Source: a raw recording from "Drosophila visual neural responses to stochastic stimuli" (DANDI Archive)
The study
The authors change ion channel expression in, or block, single cell types of the fly motion-detection circuit and ask how input timing relates to the speed tuning of the direction-selective T4 (light edges) and T5 (dark edges) cells. T4 receives excitation from Mi1 and Tm3 and inhibition from Mi4 and the amacrine cell CT1.

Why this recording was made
It is one of many, across genotypes and flies, collected to compare T4/T5 responses. This is a living female with tetanus toxin blocking synaptic output of CT1; T4 and T5 carry GCaMP6f (brighter when calcium rises). Left: fluorescence, fixed contrast. Right: dF/F against each pixel's 25th percentile in this clip, -24.4% (black) to +259.6% (white), dim pixels damped. The clip is the first 780 of 12762 raw frames, 4 averaged per frame (about 0.31 s each at the stated 13 Hz; the series header says 3 Hz, taken as an error), 0 to 59.69 s. Smoothed by 1 px, enlarged 2x; scale not recorded; orientation uncertain. Stored frames appear motion-corrected, so jumps and black margins may be artefacts; stripes or uniform flicker are probably stray stimulus light. Visual stimuli were used in the session, but what was shown when is not stored. It was not chosen for its content and may be uneventful.

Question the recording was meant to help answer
How do T4/T5 calcium signals behave during visual stimulation when CT1 output is blocked?

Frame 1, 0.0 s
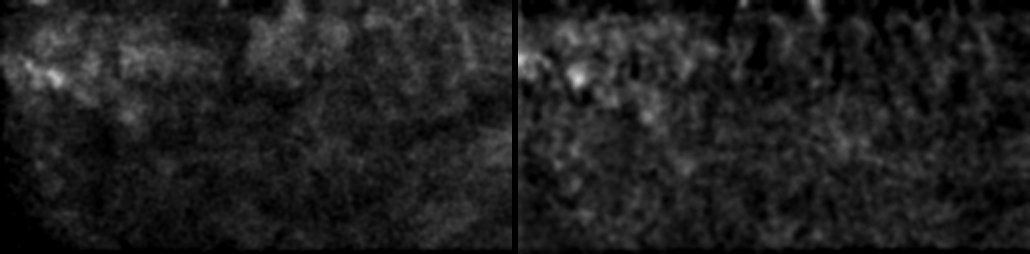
T4 and T5 are the first direction-selective neurons in the fly's ON and OFF motion pathways. In other work, T4 dendrites lie in the medulla's innermost layer and T5 dendrites in the outermost lobula layer, and their axons sort into four lobula plate layers by preferred direction. T4 compares fast excitation from Mi1 and Tm3 with offset inhibition from Mi4, C3 and CT1, so the timing of these inputs helps set which direction and speed drive it best. CT1 is a giant GABAergic amacrine cell whose terminals act almost independently in each column, and it contacts both T4 and T5. Here tetanus toxin, which cleaves synaptobrevin, should silence its vesicle release. T4 would keep Mi4 and C3 on its null side, whereas CT1 is the only known null-side input to T5 (PMC7069908), so the block might weigh more on T5. Either cell might then respond more strongly, for longer, or with altered speed tuning.

At the start, T4/T5 calcium is low across most of the tissue. GCaMP6f signal is strongest in a patchy band along one edge of the neuropil, probably dense T4/T5 processes, though the layer cannot be identified. Within that band, a few small spots sit well above their own baseline, suggesting local activity in a few neurites. It could be spontaneous, the tail of a visual response, noise, or a brain lying slightly off its usual position, which alone makes bright neurites look active; one frame cannot decide.

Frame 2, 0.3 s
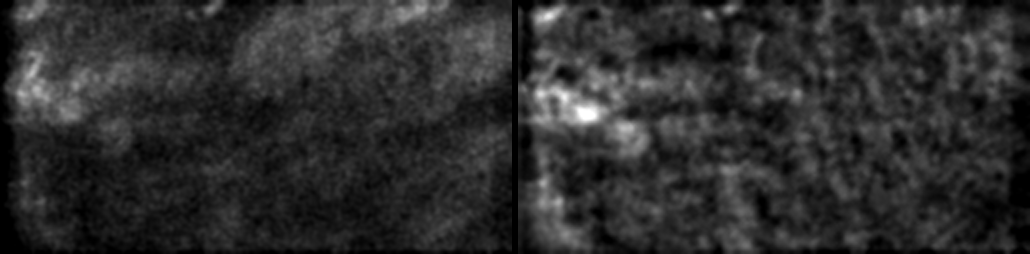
The T4/T5 processes have most likely moved rather than fired. The brightest GCaMP6f-labelled cluster and the neighbouring band are displaced together by more than the width of a single bright spot, and the band looks smeared, so the living brain probably shifted or tilted against the imaging plane. Such movement is common in tethered flies, driven by muscle contractions around the head and oesophagus, though motion correction may account for part of the jump here.

The apparent rise in the cluster is therefore weak evidence for calcium entry. Baseline is fixed to each pixel, so bright neurites sliding over normally dim tissue look like a response, and the cluster's raw fluorescence is not clearly higher than before. A small local calcium rise could be hidden within the shift. The rest of the neuropil stays low, so blocking CT1 output has not produced obvious widespread T4/T5 activity at this moment. The local activity suggested at the start is now also less certain.

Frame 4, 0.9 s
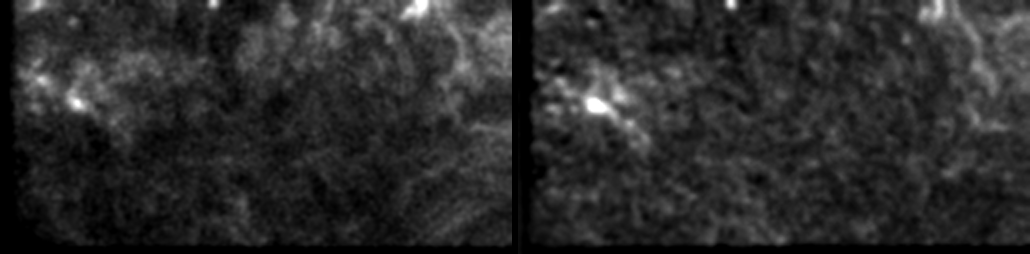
One small T4/T5 process may now carry a real calcium rise, although the brain is still moving. Followed together through the shift, the two brightest GCaMP6f spots in the labelled band change rank twice: the inner one led at the start, its neighbour nearer the field edge was stronger partway through, and now the inner one leads again. A pure sideways shift would preserve their order, but reversals that come and go with the displacement are also what a tilting focal plane would give. The better hint is that the inner process is now about 40% brighter than at the start of the clip, so either calcium entered it or it moved better into focus. A short neurite extending from that spot is also above baseline, as expected if one process were active.

Focus remains a serious rival explanation. On the opposite side of the field, thin branching fibres and a bright spot at the margin now stand out where the tissue looked diffuse, probably because the plane now cuts different neurites. Most of the neuropil stays low, so there is still no sign of a population-wide T4/T5 response with CT1 output blocked.

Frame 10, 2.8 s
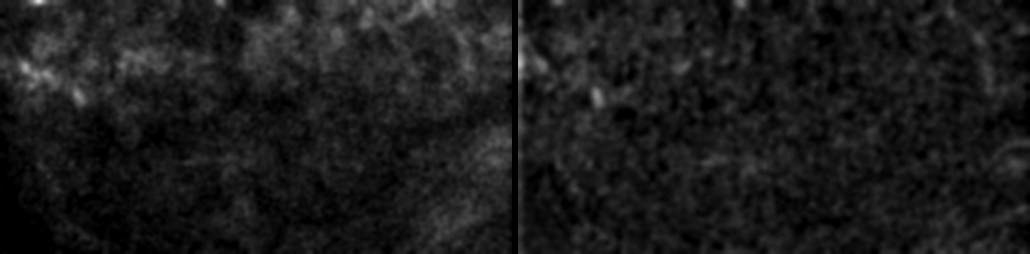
The active T4/T5 process is returning toward baseline, probably as pumps and exchangers clear its calcium and GCaMP6f releases what it had bound. Its side branches and trailing neurite fade first, over roughly the first second. The compact spot persists and dims over about two seconds while holding nearly the same place. A graded decline that continues after the large displacement has settled fits a decaying calcium signal better than sideways motion, and modestly strengthens the earlier idea of a real rise. Thin branches may clear sooner because of their high surface-to-volume ratio, but they are also the first to sink below noise.

Slow refocusing still competes: the spot changes shape, its neighbour nearer the field edge regains the higher brightness, and the fibres on the opposite side fade too, as if the original plane were returning. The wider neuropil stays quiet, so any response was confined to very few neurites, and nothing ties it to CT1 block.

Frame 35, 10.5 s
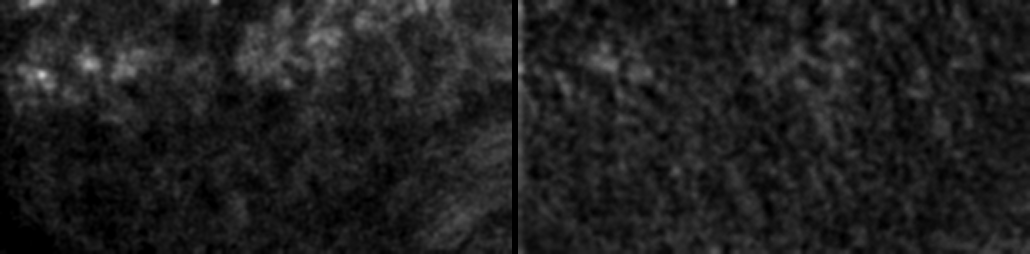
The T4/T5 population stays quiet most of the time, but produces one clear local burst. The earlier process sinks, flickers back at 3.7 s in the same place and is at baseline by about 4.3 s; renewed calcium entry or a small change of focus could each explain the relapse. Near 5.2 s, a diffuse patch in the normally dim central neuropil brightens weakly, together with fibres on the opposite side, and is gone within a second.

At 7.1 s compact deep processes rise to about double their baseline, and at 7.4 s a mid-band cluster and a central patch above them join in, forming an interrupted strip from deep tissue to the band. By 7.7 s most of it has faded. The tissue does not shift measurably during this burst, so calcium entry is the best reading. The deep processes lead by one frame, too long for a signal to spread within one small T4/T5 cell, so different neurons may be involved, or their arbors cross detection at different times.

The brain then moves: at 8 s the band blurs, and the edge cluster is bright until 9.2 s, when a row farther along the band also rises. Refocusing could explain much of this later step. No effect of CT1 block can be inferred.

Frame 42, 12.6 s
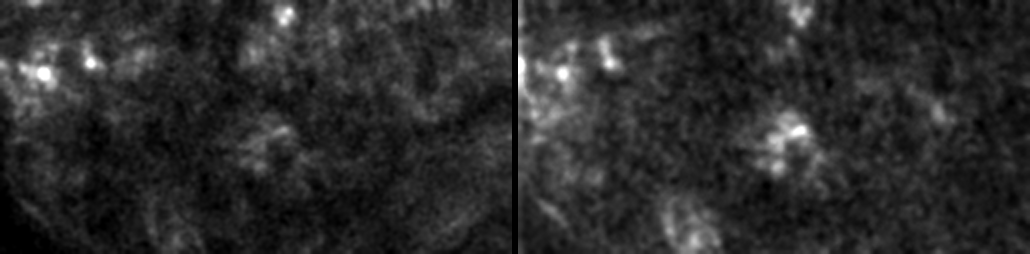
Separate groups of T4/T5 processes now show the clip's strongest and broadest calcium rises so far, switching on at different times. A cluster at the neuropil margin opposite the bright band begins to rise by 11.7 s, is strong at 12.0 s and 12.3 s, and has partly faded by 12.6 s. A process in the band's edge cluster brightens with it and stays high. The surrounding band and fibres hold nearly the same place from 11.7 to 12.6 s, so movement explains this poorly, and a fast rise with slower decay suits GCaMP6f.

At 12.6 s a compact central cluster and a spot within the band appear, as the edge cluster brightens further. The resting tissue keeps its position and texture in that frame, so this step too is best read as calcium entry.

Because T4/T5 are retinotopic, staggered local activation could reflect a stimulus crossing or jumping between their receptive fields, though none is recorded here. Without a control, it says nothing specific about CT1 block.

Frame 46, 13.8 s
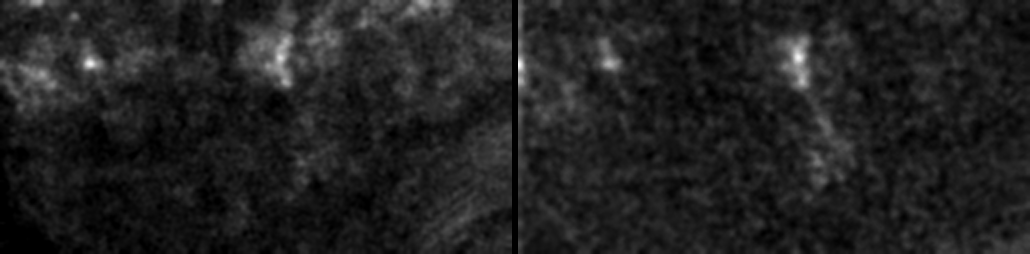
The active T4/T5 zone moves along the neuropil, then settles in one connected group. The margin cluster is well down by 12.9 s, when the central cluster is still strong and a patch farther along the band lights up diffusely. At 13.2 s a very bright process with a thin descending neurite flares beside that patch, then largely fades by 13.5 s; the central cluster halves at 13.2 s and is near baseline by 13.5 s. Together with the margin cluster's earlier start, this roughly orders the groups from the edge cluster's side toward the other end of the band within about a second, as a stimulus crossing neighbouring receptive fields would. The order is loose: an edge process dims, peaks again at 13.5 s and weakens.

From 12.9 s a mid-band process climbs steadily to 13.8 s. A thin oblique fibre links it to a fainter tuft deeper in the neuropil, as though one neuron or a small bundle had calcium in both arbors. T4/T5 cells do have a dendrite and an axon terminal joined by a thin neurite, but which end is which is unclear.

The band stays nearly stationary throughout, which favours calcium entry. No CT1 effect can be inferred.

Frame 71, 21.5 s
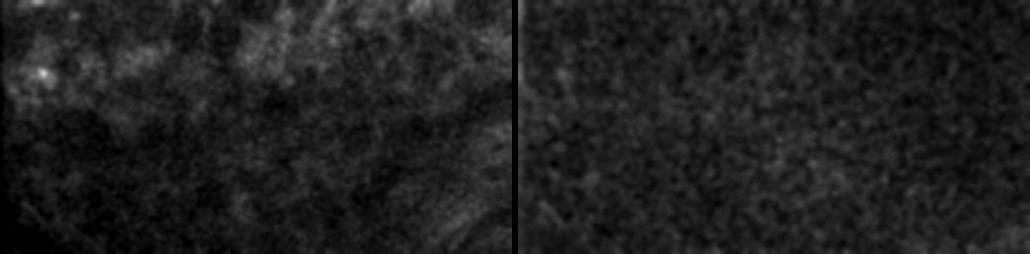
T4/T5 activity moves to new groups of processes in a series of weaker bursts separated by near-silence. The linked band process fades gradually, losing about half its signal over a second, while the edge cluster flares alone at 14.8 s. By 15.1 s a patch deep in the neuropil is raised along with part of the band. At 16.3 s a diffuse rise spans band spots, the tissue below them and a deep patch, and at 16.9 s spots farther along the band join; this is weaker and less widespread than the episode at 12.6 to 13.2 s. By 17.8 s a compact band cluster and a different deep patch are active instead. The tissue stays nearly in place, so calcium entry into successive neurite groups explains this better than movement.

Activity is near baseline by 19.1 s, but band spots rise again at 19.7 to 20.0 s. At 20.9 s a band spot, processes just below it and a compact deep cluster switch on together from baseline; they weaken at 21.2 s and are almost gone by 21.5 s.

Silencing CT1 output therefore leaves these cells able to fall quiet, probably through their remaining inhibition, weaker drive and calcium clearance; whether it lengthens responses needs a control.

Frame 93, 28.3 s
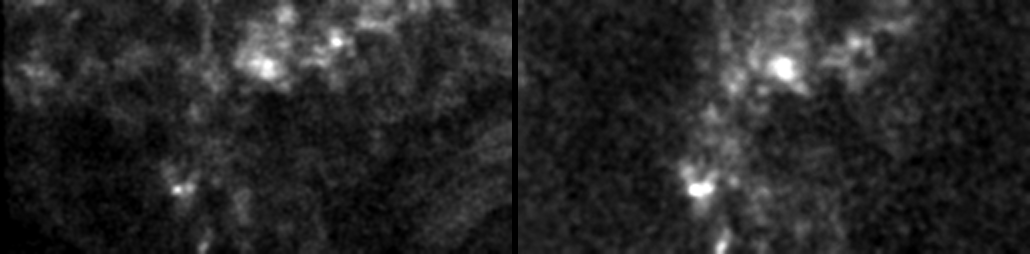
After a quiet stretch broken by one small burst, the T4/T5 population produces its brightest activity so far, in strips that run from the labelled band into deeper neuropil. A compact process just below the edge cluster rises at 22.2 s, is strong at 22.5 s and fades by 23.1 s; the brain shifts at 22.8 s, leaving paired dark and bright edges, but the process was already brighter than its neighbours before that. A faint deep patch and a band spot rise at 24.6 to 24.9 s.

A diffuse strip joins band and deep tissue at 26.2 s and is intense by 26.5 s. By 27.1 s a row of band processes farther along is more intense still, with fine neurites converging deeper, and it fades by 28.0 s. A second strip on its other side then ignites, compact deep processes being strong at 28.0 s and the band cluster above them only at 28.3 s, when part of the row rises again.

The band and opposite-side fibres hold their places, so calcium entry is the better explanation. Strips spanning both zones suggest arbors of retinotopically aligned cells, although the deep lead of one frame may mean different neurons. The back-and-forth order suggests separate locations visited in turn rather than one steady sweep. Lost CT1 inhibition could enlarge these responses, but that needs a control.

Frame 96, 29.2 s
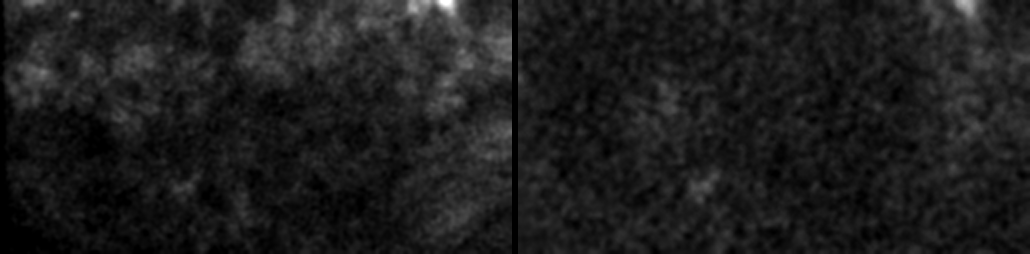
The activated T4/T5 strip shuts down within about a second, while a neighbouring group takes over briefly. The band cluster dims in steps from 28.3 s to near baseline by 29.2 s, as expected when calcium entry stops and pumps and exchangers clear the ion. The compact deep processes, which had lit up first, also hold on longer: they are still clear at 28.9 s, then lose about two thirds of their signal by 29.2 s. If these are arbors of the same cells, the longer signal could reflect different calcium loads or extrusion, but they may belong to different neurons.

Meanwhile, processes at the far end of the band, away from the early edge cluster, and a patch at the adjacent margin flare by 28.6 s and remain bright at 28.9 s; by 29.2 s the patch has faded and this far-end group has weakened. This fits another local, retinotopic handover. The resting tissue keeps its position and texture through these frames, so the decline is most simply a fall in calcium.

CT1 block thus does not prevent rapid termination here, though whether it slows it needs a control.

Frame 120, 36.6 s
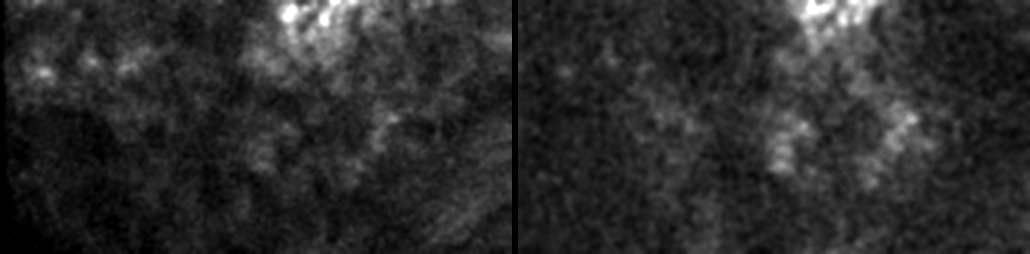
The T4/T5 population fires in a succession of local groups with little rest between them. At 30.2 to 30.5 s a mid-band patch and the far-end group are active, and a thin neurite, roughly in line with the patch, carries raised calcium far into the deeper tissue. It may link arbors or lead toward a cell body, but its connection to the patch is not visible. By 31.7 s that patch and neurite have dimmed, while a neighbouring branched process flares and then fades within about 0.6 s.

The site below the early edge cluster lights up again at 32.6 s with the same shape as at 22.5 s. At 33.2 to 33.8 s the row of processes farther along the band is as intense as at 27.1 s and in the same pattern, so the same neurites are probably driven repeatedly. Part of the early edge cluster rises as the row declines by 34.2 s.

At 35.4 s a compact deep cluster appears with little matching band signal and is gone by 36.0 s. At 36.6 s it returns with a second deep group, as band processes at the field border become intense. Band and deep zones are thus not always active together; different T4/T5 neurons may respond in turn. Small shifts near 36 s probably affect faint changes, but not these compact flares.

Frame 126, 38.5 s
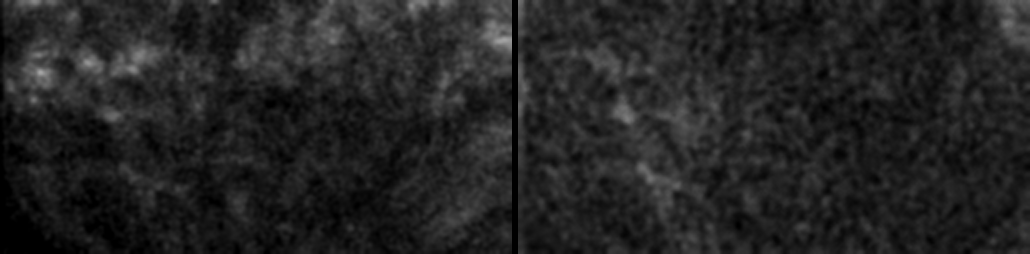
T4/T5 activity jumps between distant groups, with each burst lasting about half a second to a second. The intense band group and both deep groups fade by 37.2 s, just as a group around the early edge cluster rises. That group then dims, and at 37.5 s band processes near the earlier intense group flare again, now with a U-shaped process below them and a deeper clump. The U holds its place and brightens through 37.8 s, which favours calcium entry. This quick alternation strengthens the case for stimulation at separate retinotopic sites over one smooth sweep, though spontaneous activity remains possible.

At 38.2 s this group is down to roughly half and diffuse, while a process at the neuropil's corner flares; by 38.5 s the group is at baseline and the corner process persists before weakening. A fall spread over two frames is what GCaMP6f would give when calcium entry stops. Small tissue shifts continue near 37 s, so fine features are less certain. At 38.5 s a faint, broken oblique line from near the early edge cluster into deeper tissue may be a T4/T5 neurite, active or newly in focus. Without CT1 output, activity can still be brief and local.

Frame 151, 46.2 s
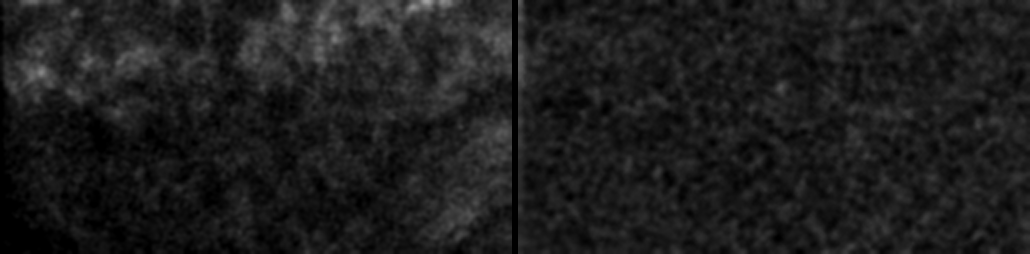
T4/T5 activity continues as separate local bursts, then falls back to baseline. After a rise in the early edge cluster at 38.8 s, a mid-band patch and deep tissue brighten together at 39.4 s. At 39.7 s an arch-shaped deep process with a stalk is active beneath the fading patch; a faint line between them hints at one cell or small bundle, but does not prove a link. By 40.9 s only a diffuse deep patch remains.

At 42.2 to 42.5 s the far-end group and the adjacent margin are intensely active, with a curled arbor beneath them and a distant band spot. The opposite-side fibres brighten from 41.2 s, about a second before this burst, so a depth change probably adds to it. A margin process still holds about 40% of its peak at 43.7 s. A mid-band process and deeper strands follow at 44.3 to 44.6 s, and at 44.9 to 45.2 s the site below the early edge cluster flares again, with the same shape as at 22.5 and 32.6 s; all is quiet by 46.2 s.

Recurrence at one site, some ten seconds apart, suits repeated drive of the same neurites. Without CT1 output, the population still returns to quiet between bursts. Remaining inhibition such as Mi4's onto T4 may help, but this clip cannot test that.

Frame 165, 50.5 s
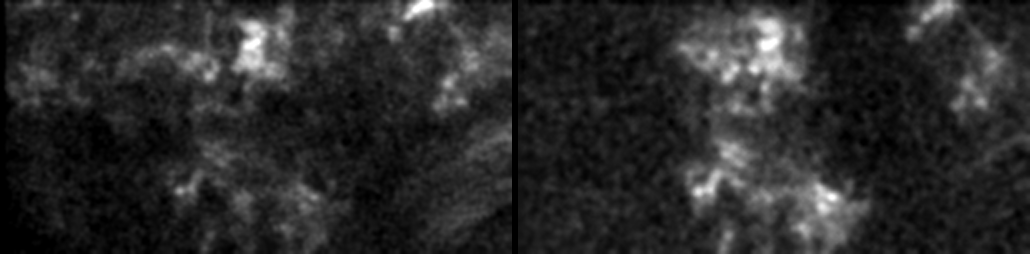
The T4/T5 population builds from weak local bursts to one of the clip's broadest and strongest episodes, with several groups active at once. After near-quiet at 46.8 s, a mid-band patch rises modestly at 47.7 s and is gone by 48.3 s. Activity then shifts to the far-end group, which is intense at 48.9 s above a curled process. By 49.8 s that curl has faded and a different branched process nearer the margin is active, peaking at 50.2 s.

At 50.2 s a forked deep process is already starting to rise while the mid-band is still at baseline; one frame later, at 50.5 s, the mid-band cluster flares together with the full fork and a second deep group, as the far-end and margin processes begin to decline. The fork lies where the deep processes of the 28.0 s strip lay, with a similar shape, and again it leads its band partner by about 0.3 s. The same retinotopic site was probably driven twice, although such a lead suggests that band and deep signals need not come from the same cells.

The band's outline holds its place, so calcium entry explains this far better than movement. A stimulus covering several receptive fields could recruit these groups together. Lost CT1 inhibition might widen the response, but that needs a control.

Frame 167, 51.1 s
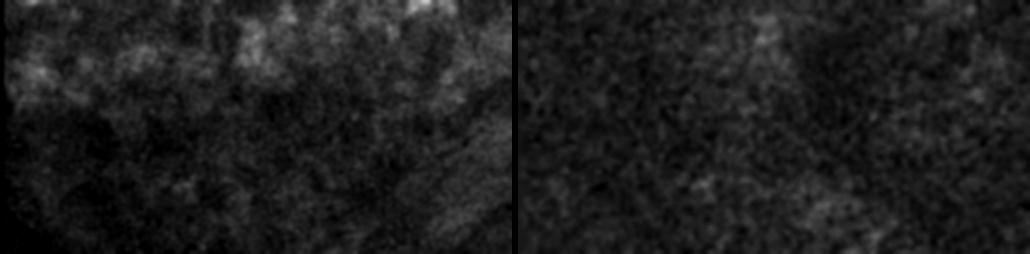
The broad T4/T5 episode subsides within about 0.6 s. The forked deep process falls from about 150% above baseline at 50.5 s to 90% at 50.8 s and under 40% at 51.1 s, and the second deep group follows a similar course. In the mid-band cluster the outer parts go first while a bright core persists at 50.8 s; by 51.1 s it is near baseline, leaving only faint traces in the core and the deep groups. Losing about half the signal per frame at distant sites is what a fast indicator would give if calcium entry stopped across the groups at nearly the same moment, with the most heavily loaded processes staying visible longest. A spot near the early edge cluster, raised only at 50.8 s, is too brief to count as a new response.

The shared decline could mark the end of a common drive, such as a stimulus. The resting tissue keeps its position and texture across these frames, so a depth shift is not needed to explain it. Even a widespread response therefore need not linger without CT1 output, though normal decay speed requires a control.

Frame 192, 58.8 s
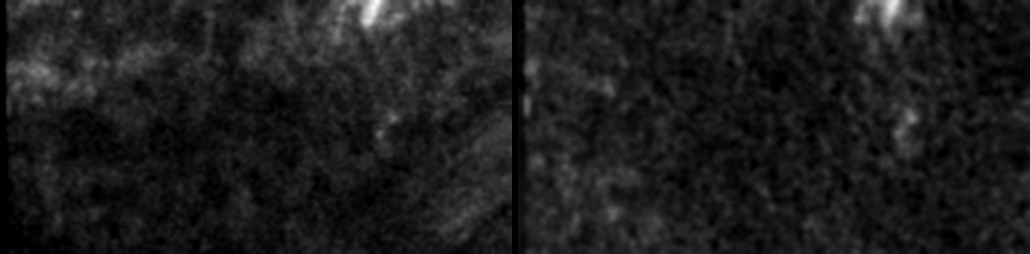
The T4/T5 population returns to local bursts after the broad episode, and one site below the far-end group is recruited repeatedly. A pair of spots there is clearest at 52.0 s and fading by 52.3 s. At 52.9 s a mid-band cluster and deeper spots flare from near baseline, strongly but for only about 0.6 s. A patch below the early edge cluster and a deep, thin neurite then rise weakly at 53.5 to 53.8 s.

By 54.8 s the site below the far-end group is active again, peaking at 55.1 s as a chain of curled processes strung from near the field edge into deeper tissue; all is near baseline by 56.0 s. A band process flares at 56.6 s. The site returns at 57.5 s and peaks at 57.8 to 58.2 s together with a band process at the field edge. That process dips and is bright again at 58.8 s, while the deep site has shrunk to the same pair of spots as at 52.0 s.

The recurring pair suggests that the same neurites are driven again, perhaps by repeated stimulation of one retinotopic location, whereas the curled chain has a different outline and may be other cells. Edge and deep signals rise together but part later. Quiet still separates bursts without CT1 output.

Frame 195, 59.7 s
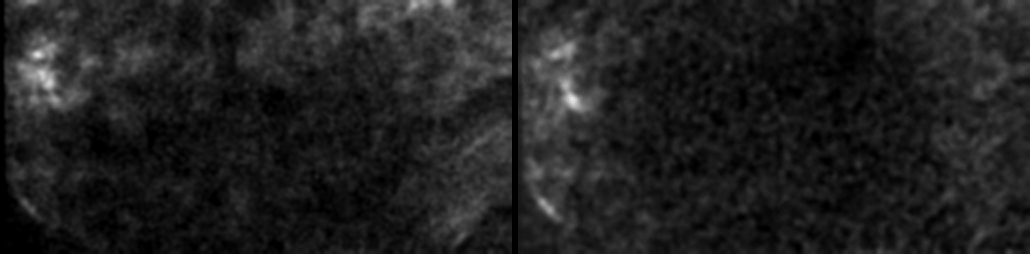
T4/T5 activity passes from the far end of the band back to the early edge cluster as the clip ends, although movement now blurs the reading. The deep pair fades almost completely by 59.1 s while the band process at the field edge stays intense, so the two decay independently. Activity also spreads to neighbouring processes: one brightens at 59.1 s, and others farther along the field edge at 59.4 s as the first weakens. By 59.7 s little remains there, which fits recruitment of adjacent neurites followed by calcium clearance.

Spots near the early edge cluster, faint at 58.8 s, strengthen in the same place by 59.1 s, so they may have been the start of a real rise. By 59.4 s that cluster is strongly raised, and it stays so at 59.7 s. However, fine opposite-side fibres sharpen at 59.4 s and a thin curved line appears along the tissue margin at 59.7 s, so refocusing probably inflates the later step.

Without CT1 output, the cells still show local, short-lived bursts; whether these are larger, longer or differently tuned needs stimulus timing and controls.

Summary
T4 and T5 compute motion direction by combining inputs with different timing. Here their GCaMP6f reports calcium while tetanus toxin should silence CT1's GABA release. Changes in the first 3 s are confounded by brain movement, but a strip of deep and band processes rises clearly at 7.1 to 7.4 s in still tissue. From 11.7 to 13.2 s several groups light up in rough order along the neuropil. Weaker bursts follow, as at 16.3, 20.9 and 22.5 s. The brightest activity comes at 26.5 to 28.9 s, in strips joining the band to deeper neuropil, and bursts continue with little rest to 45.2 s, including an intense row at 33.2 s. After a pause, a broad episode at 50.5 s subsides by 51.1 s. Further bursts follow (52.9, 55.1, 57.8 s), ending in the early edge cluster at 59.4 to 59.7 s, where refocusing contributes. Between bursts the cells return to near baseline, as at 29.5 and 46.2 s. The tissue is mostly steady after 11 s, so calcium entry explains the strong bursts best.

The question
The movie answers the question partly, and only descriptively. With CT1 output presumably blocked, T4/T5 calcium rises in local, sometimes strong bursts, typically about 0.7 s wide at half height, and then falls back (19.1, 29.5, 46.2, 51.1, 56.0 s). Losing CT1 output thus does not leave these cells continuously active or prevent rapid termination. Remaining inhibition, such as Mi4's onto T4, could contribute, but is not tested. Bursts in one available fly without the block (an Mi1-driver control) are about 1.0 s wide, so nothing here suggests longer responses, although one fly with unknown stimuli and a different field cannot settle it. Stimulus times are not stored, but in two other CT1-block flies and that control, activity sweeps across the tissue at about 10 to 14 s and back at about 33 to 36 s. That agreement implies a shared stimulus schedule, and this clip's ordered activation at 12.0 to 13.2 s probably belongs to it. Its many other scattered bursts cannot be assigned, so spontaneous activity remains possible, and amplitude, speed and direction tuning stay untested.

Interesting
First, band and deep groups often activate together, sometimes through a joining strip (26.5, 28.3 s), but at other times separately (35.4, 59.1 s). They may be dendrites and axon terminals of aligned T4/T5 cells, mixed with unrelated neurons. I am moderately confident of the co-activation, but not of its anatomy. Sparse labelling with volumetric imaging would test it.

Second, deep processes lead their band partner by about 0.3 s in three strips (7.1, 28.0 and 50.2 s), and at 28.3 to 28.9 s they also outlast it. Such a lead is long for spread within one small cell, so different neurons, or different calcium loads, may be involved. Confidence is moderate for the lead and low for its cause; faster imaging of single cells would help.

Third, the same shapes return: a process below the early edge cluster at 22.5, 32.6 and 44.9 s, a band row at 27.1 and 33.2 s, a deep fork at 28.0 and 50.5 s, and a pair of spots at 52.0 and 58.8 s. The same neurites are probably driven repeatedly, by a stimulus or internally. I am fairly confident of the recurrence. Repeated local stimuli, darkness and CT1-intact controls would separate these causes.

